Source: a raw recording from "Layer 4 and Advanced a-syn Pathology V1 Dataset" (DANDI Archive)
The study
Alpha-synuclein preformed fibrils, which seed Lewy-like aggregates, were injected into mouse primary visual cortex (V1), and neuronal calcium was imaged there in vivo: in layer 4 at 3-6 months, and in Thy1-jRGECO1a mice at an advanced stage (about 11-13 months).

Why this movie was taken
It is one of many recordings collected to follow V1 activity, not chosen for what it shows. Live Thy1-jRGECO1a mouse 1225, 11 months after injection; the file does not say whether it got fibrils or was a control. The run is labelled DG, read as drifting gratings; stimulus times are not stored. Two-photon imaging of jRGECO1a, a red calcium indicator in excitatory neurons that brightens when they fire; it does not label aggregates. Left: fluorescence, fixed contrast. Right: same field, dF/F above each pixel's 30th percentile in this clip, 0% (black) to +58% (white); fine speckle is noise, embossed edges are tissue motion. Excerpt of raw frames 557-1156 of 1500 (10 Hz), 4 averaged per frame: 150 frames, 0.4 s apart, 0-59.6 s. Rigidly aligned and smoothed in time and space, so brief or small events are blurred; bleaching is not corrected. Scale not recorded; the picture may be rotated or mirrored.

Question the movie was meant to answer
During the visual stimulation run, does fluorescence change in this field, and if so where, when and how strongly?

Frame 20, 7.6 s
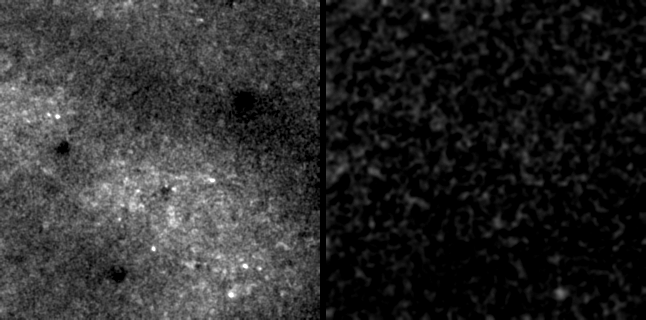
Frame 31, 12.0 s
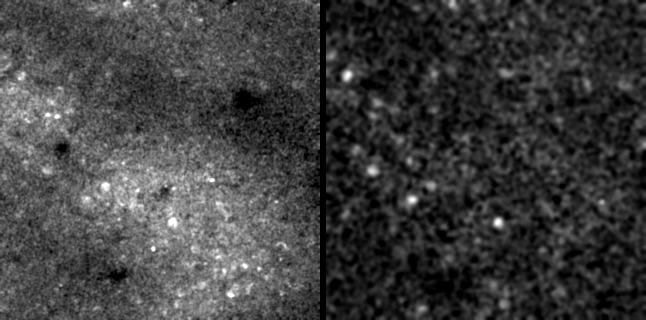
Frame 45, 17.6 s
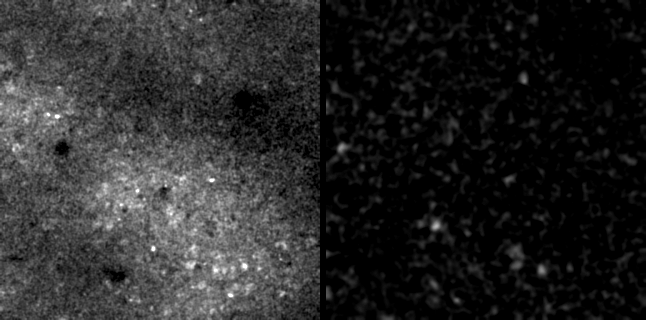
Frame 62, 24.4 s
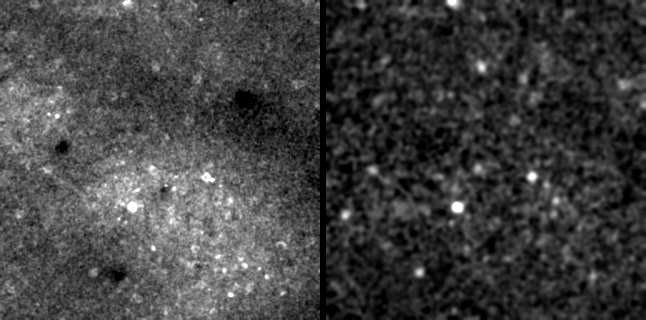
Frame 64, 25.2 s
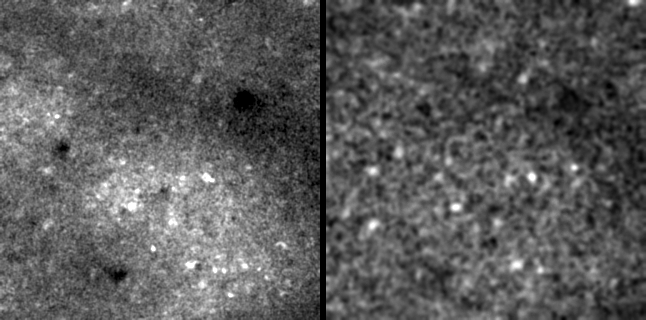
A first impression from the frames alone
Fixed-order handover: an early group fires first, and the neuron nearest the vessel fires about 1-2 s later. Seen: the neuron just right of the central vessel fires at about 5.6, 25.6, 37.2, 49.2-49.6 and 57.6 s, nearly the same point of the 4 s cycle. In four of these bouts it follows the farther neighbour and the neuron left of the vessel (4.8, 24.4-25.2, 47.6, 56.4 s). The summary notes the late phase but not the repeated order. Both neighbours are visible near 25.2 s, so this is not one displaced cell. Established: V1 contains onset, sustained, offset and grating-phase responses. Inference: an offset or delayed response, a grating-phase difference, or a short internally generated sequence.

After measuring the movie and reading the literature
One visual-cortex cell fires late in each cycle
In one minute of recording from mouse visual cortex, one neuron fired six times, each within the same 0.4-second window of a 4-second cycle that is probably the grating stimulus, and a neighbour had usually fired 1 to 2.5 seconds before, which fits early and late responses to the same stimulus better than a signal passed from cell to cell.

The test that would settle this, alignment to grating onset, offset and direction, cannot be run: stimulus times are not stored and the excerpt is 60 s. What follows concerns six events of one cell in one movie.

The first reader saw an early group firing and the neuron nearest the vessel (N) following. The cells are real and distinct: the farther neighbour (F) and N light in different frames and are uncorrelated at zero lag. N fires six times, at 5.6, 17.6, 25.6, 37.2, 49.6 and 57.6 s.

The strong fact is N's timing. In 6 of 6 events its half-rise lies 0.64-1.00 s into a 4 s cycle. The period is the best of a scan (p = 0.003), holds at three neuropil weights, and the maximum across 432 regions exceeds all 300 block shuffles. The field follows the same period in the grating movies: first component in this one and three of four others, second in the fourth; its share is 0.01 in this mouse's one spontaneous run. I infer, but cannot show, that it is the stimulus trial.

The fixed order is weaker. Five of six N events follow an F onset within 3 s, 2.8 expected from phase alone; p is 0.003-0.052 across thresholds, uncorrected for choosing the pair. N at 17.6 s has no F before it, the strong F bout at 51.6 s has no N after it, and the cell left of the vessel gives p = 0.086. In the five paired bouts N's phase varies less (SD 0.14 s) than its lag after F (0.64 s), though two long lags drive much of that. N also goes with distant cells S1, S3 and S4, even without the cycle mean.

The best reading is ordinary diversity of visual responses: N is a late, stimulus-timed cell, perhaps an offset, slow-onset or phase response. Against it: F-N coupling exceeds 14 of 14 whole-cycle shifts, which phase alone does not explain. Shared orientation preference would, but is untested. F is loosely locked (R 0.42-0.50), only 11 of 432 regions are strongly locked, and early and late groups are clear in only one of four other grating movies. An internal sequence is not excluded.

Smoothing and averaging blur onsets but did not create the rhythm, since the spontaneous run was processed alike. Saturation limits A most.

No source paper was found. Nearest is PMC11289260, on onset and offset response features in mouse V1; delayed V1 responses (PMC4537103) and response sequences (PMC10212951) are also in print. Nothing can be said about alpha-synuclein.

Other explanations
1. Internally generated sequence or F-to-N drive (about 9%). For: 5 of 6 N events follow F; coupling exceeds 14 of 14 whole-cycle shifts. Against: N at 17.6 s without F, F bouts without N, lag more variable than phase; 1-2.5 s is very long for a direct connection (established knowledge).
2. Selected coincidence between two independently driven cells (about 10%). For: 6 events, pair picked from hundreds of cells, p = 0.003-0.052 uncorrected, 1.5% of ordered pairs score as high; of 1032 pairs above 0.32, about 624 are expected after shuffling. Against: N's own locking survives period-scan and 432-ROI tests.
3. Tissue motion or focus (under 2%). Against: no correlation with lateral shift, and the cells light separately. Axial motion was not measured.
4. Neuropil contamination (about 1%). Against: locking holds at neuropil weights 0, 0.7 and 1.0.
5. Alpha-synuclein effect: untestable, injection status unknown.

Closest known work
Nearest opened: PMC11289260 (passages). Mouse V1 single-neuron responses show varied features after stimulus onset and offset. Same: diversity of time course in V1. Differs: firing rates, 1 s dot fields, no fibrils. Left as new here: only that one cell in one 11-month mouse is locked this tightly late in a 4 s cycle.
PMC4537103 (passages opened): brief grating flashes give early and long-delayed V1 responses of about 2 s; it refers to the well-known OFF response. Differs: flashes; delayed field activity was not evident for flashes above 200 ms.
PMC10212951 (passages opened): stimulus-specific rank-order sequences in monkey V1/V4. Differs: species, electrodes, latencies of hundreds of ms.
PMC6181368 (passages opened): Thy1-jRGECO1a V1 cells follow gratings; half-decay 110-180 ms. Differs: no fibrils, no order analysis.
PMC8643497 (passages opened): cortical imaging after striatal fibrils; no grating result in the passages found.
PMC10849505 (abstract only): learned stimulus timing in mouse V1; not opened.

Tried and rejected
- Pooled event times: no clear 4 s peak.
- Matching cells in the other two movies of this mouse: failed.
- First A trace: no threshold crossings because of saturation and high variance; replaced by unsaturated pixels.
- Control periods 3.0, 3.33, 3.53, 4.29, 5.0, 6.0 s: 0 ROIs pass, 11 at 4.0 s.
- Threshold and neuropil changes: N's locking stable, order p 0.003-0.052.
- Lateral motion: rejected.
- Processing: averaging 4 raw frames and 1-2-1 smoothing blur onsets by about 0.4-0.8 s (inference), so lag precision is limited. The same processing gives no 4 s rhythm in the spontaneous run, so it did not create the rhythm.

